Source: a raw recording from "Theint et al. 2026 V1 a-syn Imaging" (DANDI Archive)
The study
Thy1-jRGECO1a mice were injected in primary visual cortex (V1) with either alpha-synuclein pre-formed fibrils, which seed aggregates like those of Lewy body dementias, or a control solution. They were imaged awake through a cranial window over the following months, to ask how cortical alpha-synuclein pathology affects spontaneous and visually evoked activity.

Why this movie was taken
It is one of many recordings, not chosen for its content. This one is spontaneous activity in front of a black screen, 6 months after injection; the file does not say which injection this mouse got. Awake, head-fixed, upper layers of V1, two-photon imaging at 10 Hz. jRGECO1a is a red calcium indicator that brightens in neurons and their processes when they fire; aggregates are not reported. Left: fluorescence, fixed contrast. Right: same field, dF/F against each pixel's 30th percentile in this clip, black 0% to white +70%, smoothed; its faint flickering grain is photon noise. Excerpt of 600 of 3000 raw frames, 4 averaged per frame (0.4 s), 0 to 59.6 s. Rigidly aligned; motion in depth remains, bleaching uncorrected. Pixels 1.1 µm, each panel about 410 µm wide. The picture may be rotated or mirrored.

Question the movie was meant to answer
Without a visual stimulus, which neurons or processes in this field show calcium rises, if any, and how often, how strongly and how synchronously?

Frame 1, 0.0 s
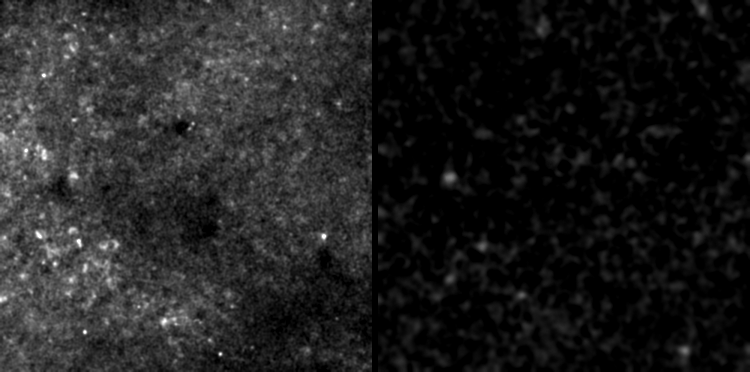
The field is a thin optical section through upper V1 of an awake mouse, where excitatory neurons, held in check by local inhibition, keep firing without visual input, driven by recurrent connections, long-range and thalamic inputs, and arousal. When a Thy1-jRGECO1a neuron spikes, voltage-gated channels admit calcium and the indicator brightens; in Thy1 lines the signal then halves within about 0.1–0.2 s as calcium is cleared (PMC6181368), so one brief burst should be nearly gone after a frame or two here. The diffuse glow is probably neuropil, the mesh of dendrites and axons. The small dark holes are probably vessels cut across, and the broader dim areas may lie under surface vessels. Compact bright bodies cluster on one side; some may be somata or dendrites, while the sharpest, steadiest points are probably jRGECO1a trapped in lysosomes, which glows but does not respond to calcium (PMC4846379, PMC6181368), or autofluorescent lipofuscin.

The experiment asks whether seeded alpha-synuclein pathology changes this ongoing activity, but this mouse's injection is unknown and aggregates are not visible, so no effect can be assigned here.

At the outset the network is mostly quiet. One roughly soma-sized spot beside a dark gap stands clearly above its baseline, by perhaps 40%, consistent with a neuron that is firing or has just fired. A few fainter spots, one in a dim zone near the field edge, may be weakly active cells or processes, and no field-wide rise suggests population synchrony.

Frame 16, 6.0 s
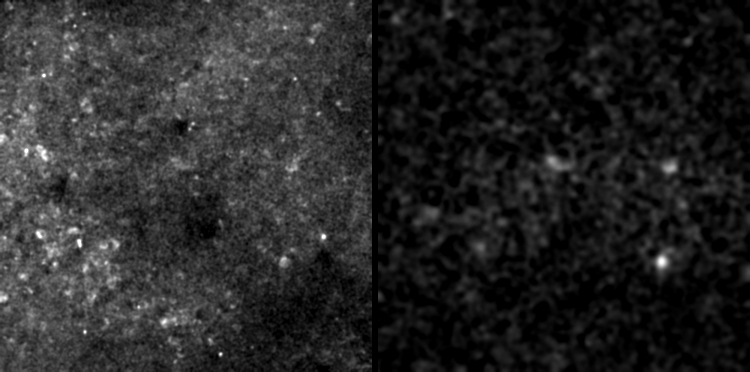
Individual neurons are firing in brief, separate bouts rather than as a population, and some already repeat. The gap-side spot active at 0.0 s fades by 0.8 s, flickers up again to about +33% at 1.2 s and is silent by 1.6 s. A body at the field edge exceeds +70% at 2.0–2.4 s, is weak by 3.6 s and is saturated again from 4.4 to 5.2 s; with so fast an indicator, the second rise needs renewed spiking. Far across the field, another cell, weakly active at 0.4 s, reaches about +100% at 4.8 s and stays high until 5.6 s, while a neighbour some 20 µm away peaks just before it, at 4.4 s; one shared episode is too little to claim coupling.

By 6.0 s those have faded and a different set is active, having begun at about 5.6 s: a round, soma-sized body at roughly +80%, and two weaker sources near +50%, one crescent-shaped, possibly cytoplasm around a nucleus. The surrounding tissue is slightly raised too, perhaps by neuropil input. The sharpest points show no shared change, which fits calcium-unresponsive indicator and argues against focus changes causing the large transients.

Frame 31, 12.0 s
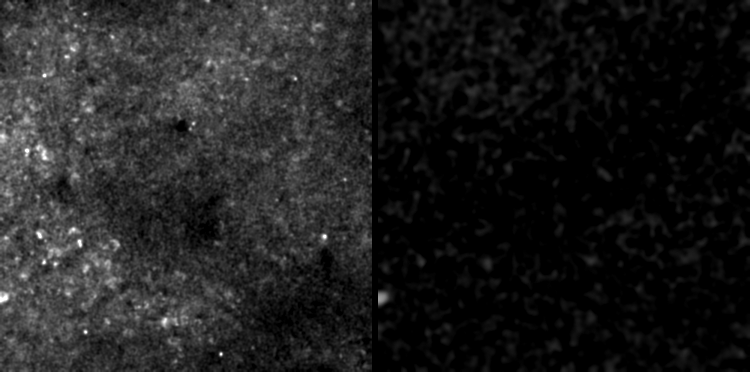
Firing passes between scattered neurons, and two of them now fire repeatedly. The three sources of 6.0 s decline through 6.4–7.2 s. The far cell that was active at 4.8 s then bursts again, to about +100% at 7.2 s, as a body in the brighter, cell-rich side of the field reaches about +60%. At 7.6 s a second cell in that side saturates abruptly and decays through 8.0 and 8.4 s, as expected from one strong burst. Such turnover is sparse, mostly unsynchronised activity.

The body cut by the field edge is the other repeater. It climbs from 7.6 s, stays close to or above the display limit from 8.0 to 9.6 s, falls to about a third of that by 10.4 s, is saturated again at 11.2 s and declines by 12.0 s. A signal held for more than a second needs continued spiking, although its position makes it sensitive to movement.

A faint rise runs obliquely across the field from about 9.2 s, peaks at 10.8–11.2 s at some 10% and is gone by 12.0 s. No matching somata join it, and steady points elsewhere neither dim nor brighten together as it collapses, so a whole-field depth shift is unlikely. A narrow strip of fixed outline could be a changing shadow from an overlying vessel, a known contaminant of two-photon signals (PMC12119086); neuropil input is not excluded.

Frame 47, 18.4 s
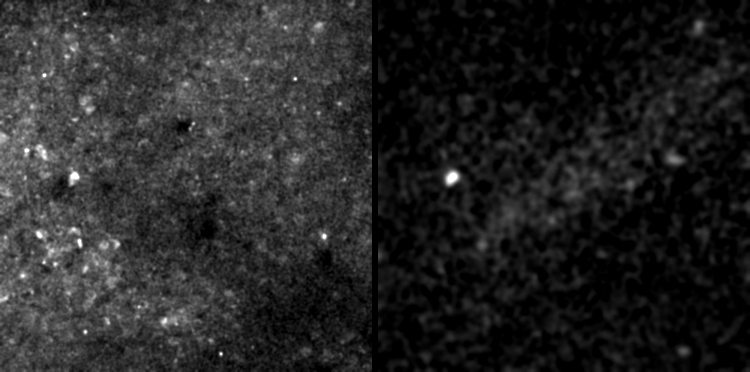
Spontaneous firing stays sparse, with cells that fired earlier taking further turns. The repeatedly active body at the field edge returns to the display limit at 12.4, 13.2, 14.4 and 15.6 s with only partial dips between, then declines steadily from 16.0 s and is almost silent by 17.6 s. Together with its rise at 11.2 s this is a run of bursts lasting about 5 s, though movement at the edge could contribute.

The cell-rich-side cell that saturated at 7.6 s rises briefly at 12.8 s and again to about +45% at 16.4 s; a neighbour and one side of a ring-shaped body reach similar levels at 16.8 s, and all fade by about 17.6 s. The crescent-shaped source of 6.0 s is active again at 16.8–17.2 s, to about +50%, and an elongated body near the field edge follows at 17.6 s. The gap-side cell of 0.0 s rises weakly at 15.2 and 16.8 s, returns to baseline, then reaches about +80% at 18.4 s, a much stronger burst.

The oblique rise returns at 18.4 s as the central dark area partly fills in. It keeps the same narrow outline as before, which fits shading by a fixed structure above the section, without excluding neuropil activity; a few weak spots accompany it, not a population burst.

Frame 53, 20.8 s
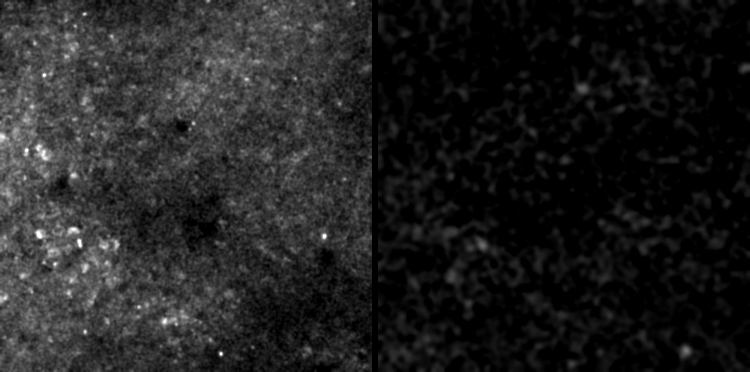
Spontaneous firing remains sparse and staggered. The gap-side cell falls from about +80% to +50% at 18.8 s, as a burst's calcium is cleared. An elongated body near the field edge is active at 19.2 and 19.6 s, to about +65%, and fades at 20.0 s, when the small source in the dim zone, weakly raised before, peaks at about +90% and then declines to about +35% by 20.8 s. Another source in the cell-rich side appears at about +50% at 20.0 s only.

The gap-side cell and the dim-zone cell both drop near baseline at 19.2 s and recover to about +50% at 19.6 s. The elongated body is at its peak in that frame, and steady points across the field do not dim, so tissue leaving the section is an unlikely cause. Calcium can clear within 0.4 s here, so both probably paused and fired again, though a shared dip in two cells more than 300 µm apart could still be chance. The diffuse rise at 20.0 s, largely gone by 20.8 s, is modest and brings no population burst.

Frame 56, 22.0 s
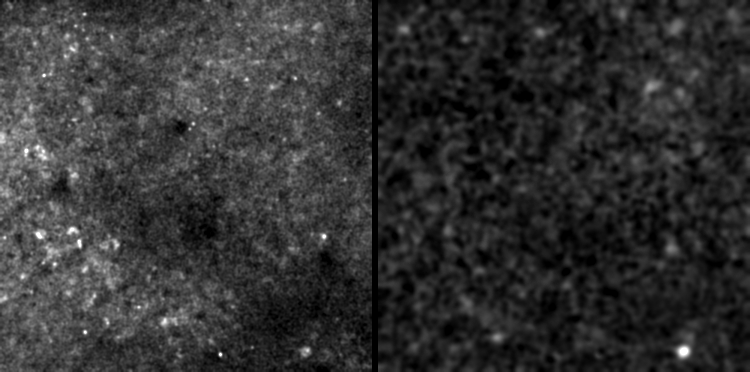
One neuron builds up a large calcium load while most of its neighbours stay near baseline. The dim-zone cell, which had already peaked at 20.0 s and was still at about +35% at 20.8 s, climbs again through +65% and +90% at 21.2 and 21.6 s to about +135% at 22.0 s, when it also stands out in raw fluorescence. A climb of over a second probably reflects repeated spiking, each spike adding calcium before the last is cleared; the cell has now been raised for about 2.5 s. Most of the climb precedes any field-wide change, so a depth shift is an unlikely sole cause.

Other somatic activity is weak: several scattered sources, one elongated and one beside the far cell, reach only about +30–40% at 21.2–22.0 s.

The diffuse background lifts by about 8–12% across the whole field at 22.0 s, not only along the oblique strip. Steady points that calcium should not control do not brighten with it, so neither brighter illumination nor less shadow explains it well; a brief wave of calcium in the neuropil, from shared input to dendrites and axons, is the likelier cause. With only one strongly active soma, it is not a burst of somatic firing.

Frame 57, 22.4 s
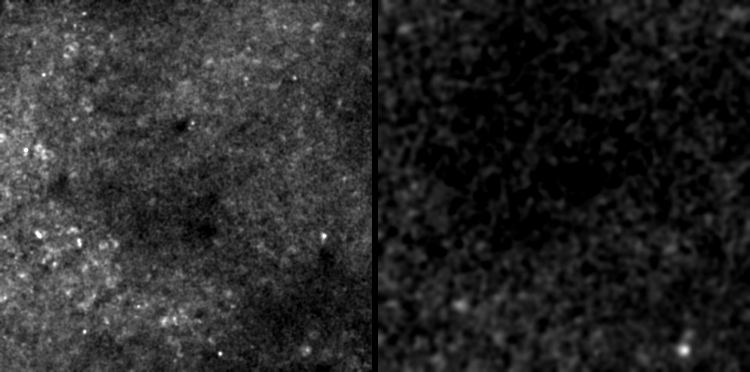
The diffuse signal falls unevenly, rather than the network falling silent. Within 0.4 s the central strip drops from about 12% above baseline to baseline and the upper tissue from about 8% to 2%, while the tissue below stays near 8%. Steady points do not dim together: as many brighten as fade, so nothing indicates that the brain moved in depth. Neuropil calcium cleared in one part of the field before another could do this, combined with the shading that repeatedly affects the central strip; the frame cannot separate them.

The elongated source fades in the same step, as a weak, brief transient would. The dim-zone neuron stays at about +90%, down from about +135%, with a faint spot beside it, so its calcium is falling but still high. One body in the cell-rich side, the one active at 7.2 s, rises to about +40%, a possible start of another bout; a single frame cannot establish its size.

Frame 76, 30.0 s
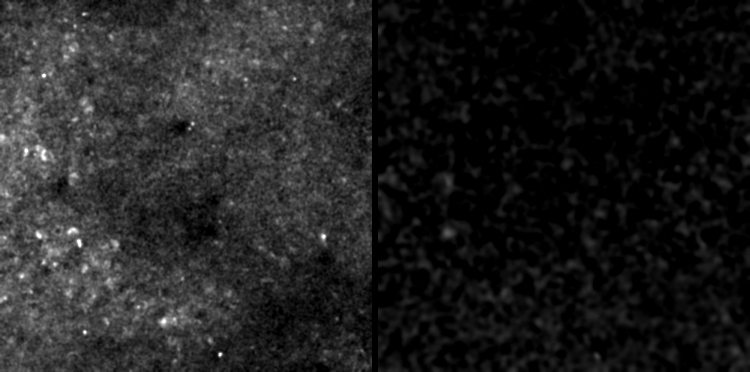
Several neurons fire repeated bouts, then the field lapses into a lull. The dim-zone neuron falls to about +50% at 22.8 s, returns to about +80% at 23.2 s, is near baseline by 24.4 s and rises once more to about +45% at 24.8 s. Its long activity is therefore a series of bouts rather than one slow decay. The cell-rich-side body that was rising at 22.4 s peaks at about +70% at 22.8 s, clears by 23.6 s and fires again, more weakly, at 25.2–25.6 s.

A soma-sized body in the same side climbs to about +45% at 24.8 s, falls to about +15%, then bursts to about +85% at 26.4 s and is gone by 27.2 s, without a matching rise in the tissue around it. These look like two bursts about 1.6 s apart. A body beside a dark hole flashes at 25.2 s, the gap-side cell is weakly raised at 26.4 s, and another body in the cell-rich side reaches about +35% at 29.2 s only.

The oblique strip brightens at 27.6 s, fades by 30.0 s and recruits no strongly active soma. No strong somatic transient appears in any frame from 27.2 s onward.

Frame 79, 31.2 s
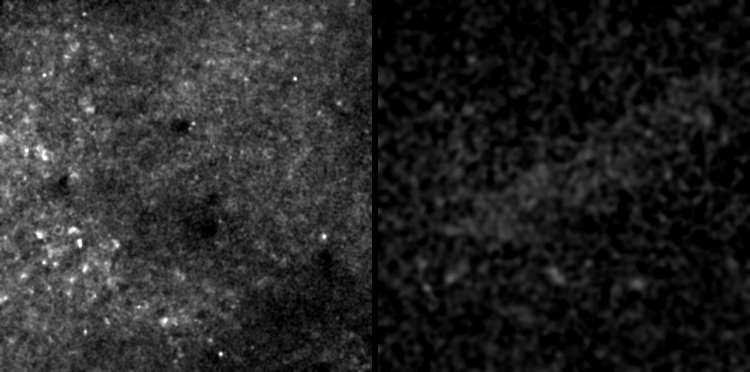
The lull continues: no neuron shows a strong calcium rise in any frame from 30.0 to 31.2 s, so at this sampling no large burst was missed. The two weakly active bodies of 30.0 s are back near baseline by 30.4 s, when only one faint spot in the cell-rich side stands out, and it does not persist.

At 31.2 s the tissue lifts again by about 10–15% along the familiar oblique strip, after a weaker, patchier rise at 30.8 s. Individual sharp points flicker in both directions, but taken together they do not change, so there is no evidence that the section shifted in depth. The strip's fixed shape again fits shading by an overlying structure, although neuropil input could add to it.

Three small sources outside the strip, one elongated, reach roughly +25–30% together at 31.2 s. They may be weakly firing cells or processes, but one frame this close to the noise cannot show synchrony.

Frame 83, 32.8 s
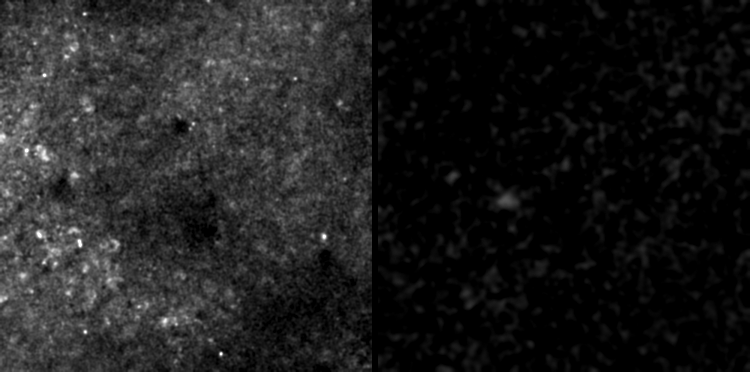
A single neuron ends the lull with a strong burst while its neighbours stay nearly quiet. The gap-side cell, the one that fired at 0.0 and 18.4 s, goes from about +10% at 31.6 s to +65% at 32.0 s, stands out in raw fluorescence, and is still as bright at 32.4 s. Such a rise within 0.4 s, with no step in the tissue around it, fits several closely spaced spikes, and holding that level for another frame needs continued firing. A weaker source at the edge of a ring-shaped body reaches about +40% at 32.4 s; one shared episode cannot show coupling.

By 32.8 s the cell is down to roughly +20%, as expected from an indicator that halves within 0.2 s. The oblique strip, raised since 31.2 s, vanishes in the same step, but steady points across the field show no collective dimming, so the cell's fall needs no depth shift. A soma-sized patch in the central dim area stays near +30% as its surroundings fall, so it may be weakly active. The three sources of 31.2 s had mostly faded by 31.6 s, leaving no sign of sustained shared firing.

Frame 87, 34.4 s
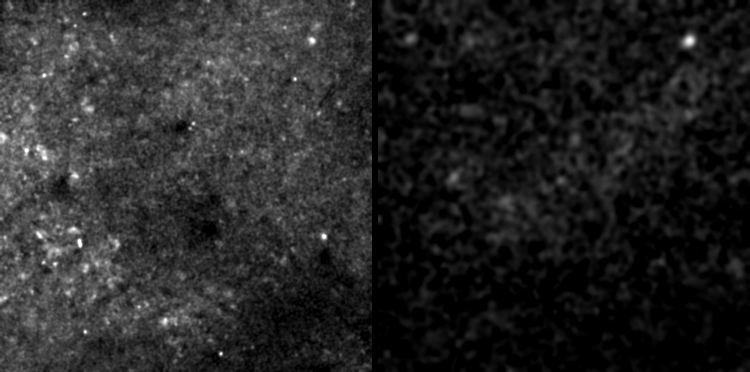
One neuron fires strongly after about a second of near-silence. Almost nothing rises above the noise at 33.2 and 33.6 s, and the gap-side cell and the central patch of 32.8 s have both returned to baseline. At 34.0 s a compact, soma-sized body near the field edge jumps from baseline to about +75% and holds that level at 34.4 s. It is the far cell that burst at 4.8 and 7.2 s, silent since about 14 s, so this neuron fires in widely separated bouts. Its immediate surroundings are near baseline at 34.0 s, and it returns at exactly its earlier position, so a burst with rapid calcium entry is much likelier than a body carried into the section.

The diffuse rise starts around the central dark area at 34.0 s and by 34.4 s reaches along the oblique strip. Staggered neuropil activity or changing shade from an overlying vessel could both do this; steady points elsewhere show no shared change. The gap-side cell's faint return, at roughly +35%, is stronger than the rise around it and may be weak firing. With one strongly active body, this is not a population burst.

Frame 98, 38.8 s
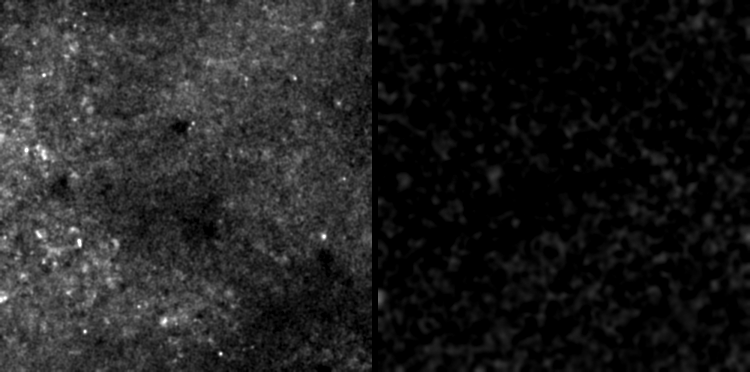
Three neurons fire strongly in turn, two of them returning from long silences. The far cell holds about +75–80% through 34.8 s, falls to +45% at 35.2 s and is near baseline by 35.6 s: a plateau of repeated spiking, then rapid clearance. It fires again, to about +50%, at 37.6 s. The gap-side cell is still weakly raised at 35.2 s, so it probably fired too.

After three small sources in the cell-rich side reach about +35–40% at 36.4 s, a soma-sized body bordering the central dark area goes from about +20% at 36.8 s to +100% at 37.2 s, appears in raw fluorescence, halves by 37.6 s and is gone by 38.0 s, a brief burst. The oblique strip stays high, at about 13%, as this cell fades, so the strip's collapse cannot explain its loss. At 38.4 s the body cut by the field edge saturates for the first time in over 20 s, then decays by 39 s.

By 38.8 s the strip has vanished and much of the upper and central tissue is at or below baseline. Only weak sources remain, with no population burst.

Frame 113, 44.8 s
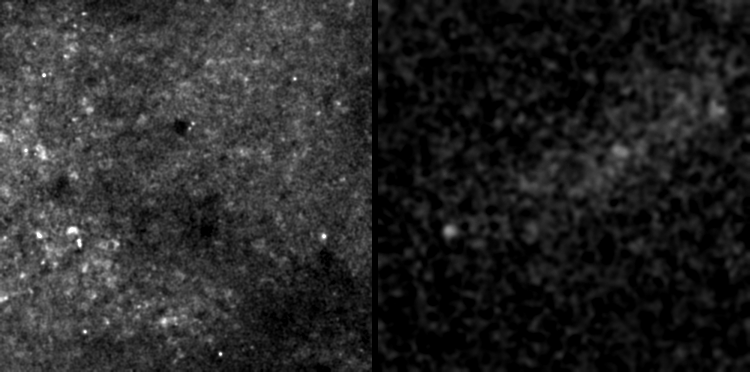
After some four seconds of sparse firing, several neurons become active together, though still a small minority. The gap-side cell fires briefly at 39.6 s (about +50%), and a soma-sized body away from the cell-rich cluster reaches roughly +40% at 40.8 s while nearly all surrounding tissue is at baseline, fading by 42 s.

The main cluster of events is at 43–44 s. The body cut by the field edge rises at 42.8 s and saturates at 43.2 s; at 43.6 s it is still saturated, the cell-rich-side cell that burst at 7.6 s saturates too, the far cell reaches about +75% and the gap-side cell about +45%. These four lie far apart and all have fired separately before. At 44.0 s the first two are falling, the far cell is nearly silent and the dim-zone cell joins at about +75%. By 44.8 s only the cell-rich-side cell remains raised, having held about +35% since 44.0 s, so it probably kept spiking.

Four overlapping cells could reflect a moment of shared drive, but cells this active will sometimes coincide. At 44.8 s a new body lights up within the strengthening oblique strip, so its brightness is partly that of the strip.

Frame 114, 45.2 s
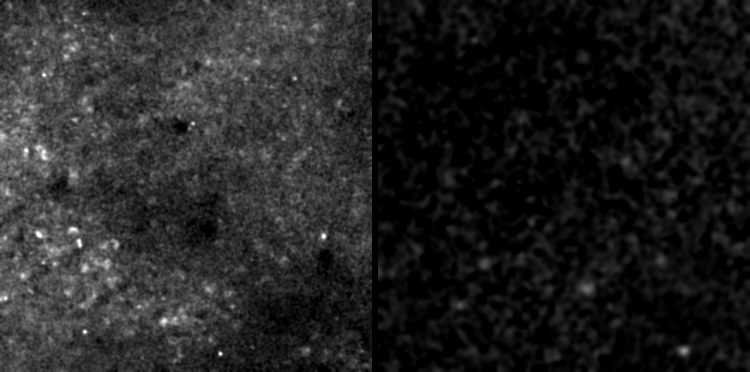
The oblique strip that strengthened up to 44.8 s collapses within 0.4 s and the central dark area widens. Steady points elsewhere show no clear shared change, so a whole-field depth shift is not supported; changing shade over the strip, or neuropil calcium clearing, remain. The soma within the strip therefore cannot be given a true decay time. Only a faint spot remains beside its position, roughly a cell's width away, and that may be a different structure.

The cell-rich-side cell that had stayed bright through 44.8 s also falls, from about +35% to +10%, and dims in raw fluorescence. It lies outside the strip, so its calcium was probably being cleared.

Two sources outside the strip stand out instead. The dim-zone cell, active at 44.0 s and nearly silent at 44.8 s, is back at about +60%, so it is probably starting a second bout. A soma-sized body nearer the centre reaches about +35%; a single frame cannot show whether it is firing or whether the two are linked.

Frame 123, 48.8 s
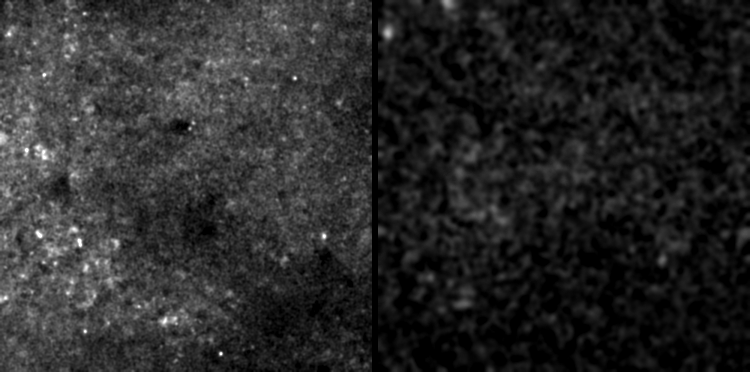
Two neurons that were active around 44 s fire strongly again, in turn, while the population stays mostly quiet. The dim-zone cell climbs from about +60% at 45.2 s to about +90% at 45.6 s and stands out in raw fluorescence although its surroundings stay near baseline. It halves by 46.0 s, is silent by 46.8 s and returns to about +40–50% at 47.2–47.6 s, a second, weaker bout. The source nearer the centre vanished by 45.6 s and stays unresolved.

At 46.4 s the cell-rich-side cell that was active from 43.6 to 44.8 s far exceeds +70% and brightens as a compact whole in raw fluorescence while the tissue around it is at baseline, which fits a strong burst. It is weak by 46.8 s and near baseline by 47.6 s. Another body in that side, the one active at 22.8 s, reaches about +40% at 47.2 s and again about +35% at 48.4 s, and a source bordering the dim zone rises at 48.4 s. The gap-side cell is weakly raised at 45.6 and 47.2 s.

At 48.0 s almost nothing is active. By 48.8 s two sources near the field edge reach roughly +45–60% as diffuse signal lifts again, so movement may contribute.

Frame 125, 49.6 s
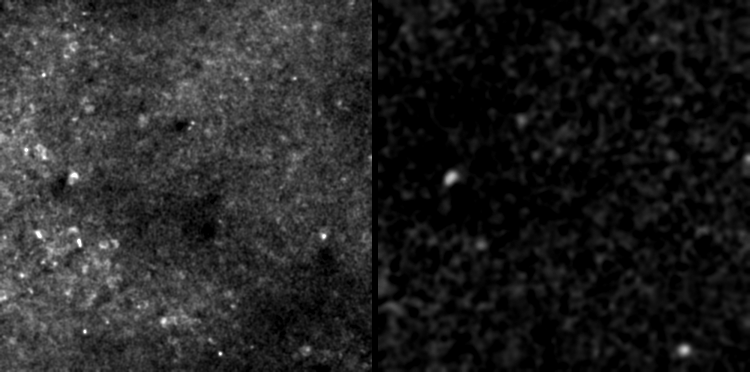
Two neurons that have fired several times already burst together while the tissue around them falls quiet. The gap-side cell rises from near baseline at 48.8 s to about +40% at 49.2 s and +55% at 49.6 s, brightening in raw fluorescence. Two successive rises suggest continued spiking that adds calcium faster than it is cleared. The dim-zone cell jumps from about +20% at 49.2 s to about +75% at 49.6 s, a rapid burst.

Diffuse signal drops at 49.6 s, but steady points across the field do not change together, and both cells appear exactly where they did before, so neither rise needs a depth shift. A third source, cut by the field edge, is more doubtful.

The two edge sources of 48.8 s fade one after the other. The gap-side and dim-zone cells lie some 320 µm apart and have been raised in the same frames before, at 19.6 s for example; with so few events this could be chance.

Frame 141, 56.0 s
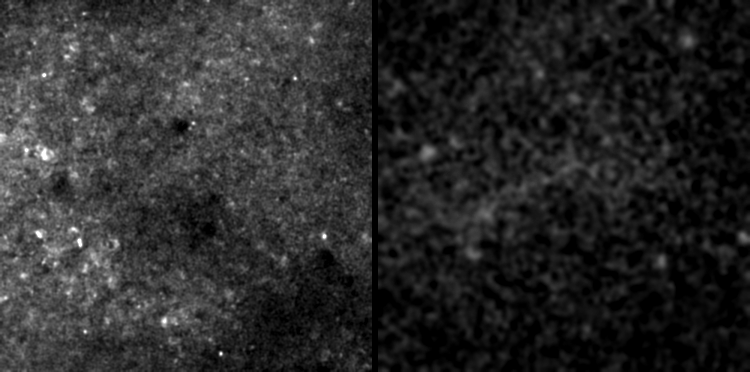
Sparse firing continues after a brief pause, and several familiar neurons become active again. The gap-side cell falls to baseline by 50.8 s, when almost nothing is active, is weakly raised at 51.2–51.6 and 52.8–53.2 s, then reaches about +45% at 54.8 s with little change around it and is quiet by 55.2 s, so a renewed burst is likely. The far cell is modestly active, at about +40%, at 51.6–52.0 s.

The other active sources are staggered. A body near the field edge peaks at about +50% at 52.8 s. At 54.0 s three separated sources are raised together. One fades at once; a body in the cell-rich side reaches about +55% at 54.4 s, weakens, then recovers to about +35% at 56.0 s, probably a second bout; the third, the cell bordering the dim zone that burst at 6.0 s, stays at +30–45% throughout, suggesting prolonged spiking. At 55.2 s one of the edge sources of 48.8 s fires alone to about +60%. This partial overlap is no population burst.

From 55.2 s the oblique strip returns, with a thin line along it at 56.0 s, perhaps a process or the edge of an overlying vessel. Shading by that vessel is plausible, though neuropil input remains possible.

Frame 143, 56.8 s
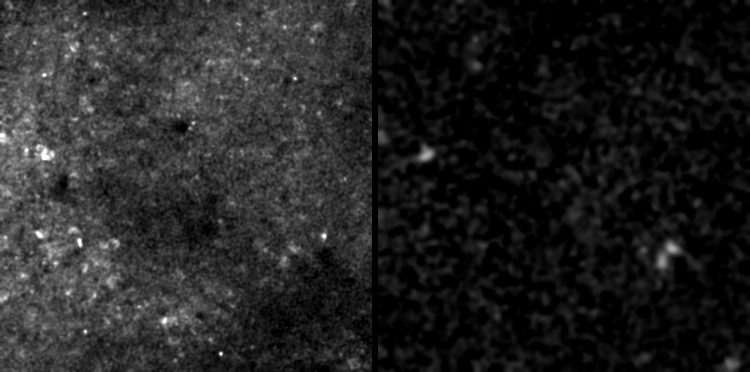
The neuron bordering the dim zone follows its prolonged weak activity with a stronger burst, and a second source then lights up beside it. The first rises from about +30% at 56.0 s to about +60% at 56.4 s, standing out in raw fluorescence although its immediate surroundings stay near baseline, so renewed spiking is likely. At 56.8 s it is down to about +45%, while the source some 20 µm away reaches roughly +55%. That source was also raised on its own at 48.4 s, which favours a neighbouring neuron over part of the same cell, but one sequence cannot show that either drives the other.

The oblique strip peaks at 56.4 s, at about 18%, and collapses by 56.8 s. Both cells lie outside it, and steady points across the field do not change together, so the second source was probably not carried into the section. The cell-rich-side body falls to about +15% at 56.4 s and returns to about +50% at 56.8 s, most simply a further bout. The other sources are faint, so there is no population burst.

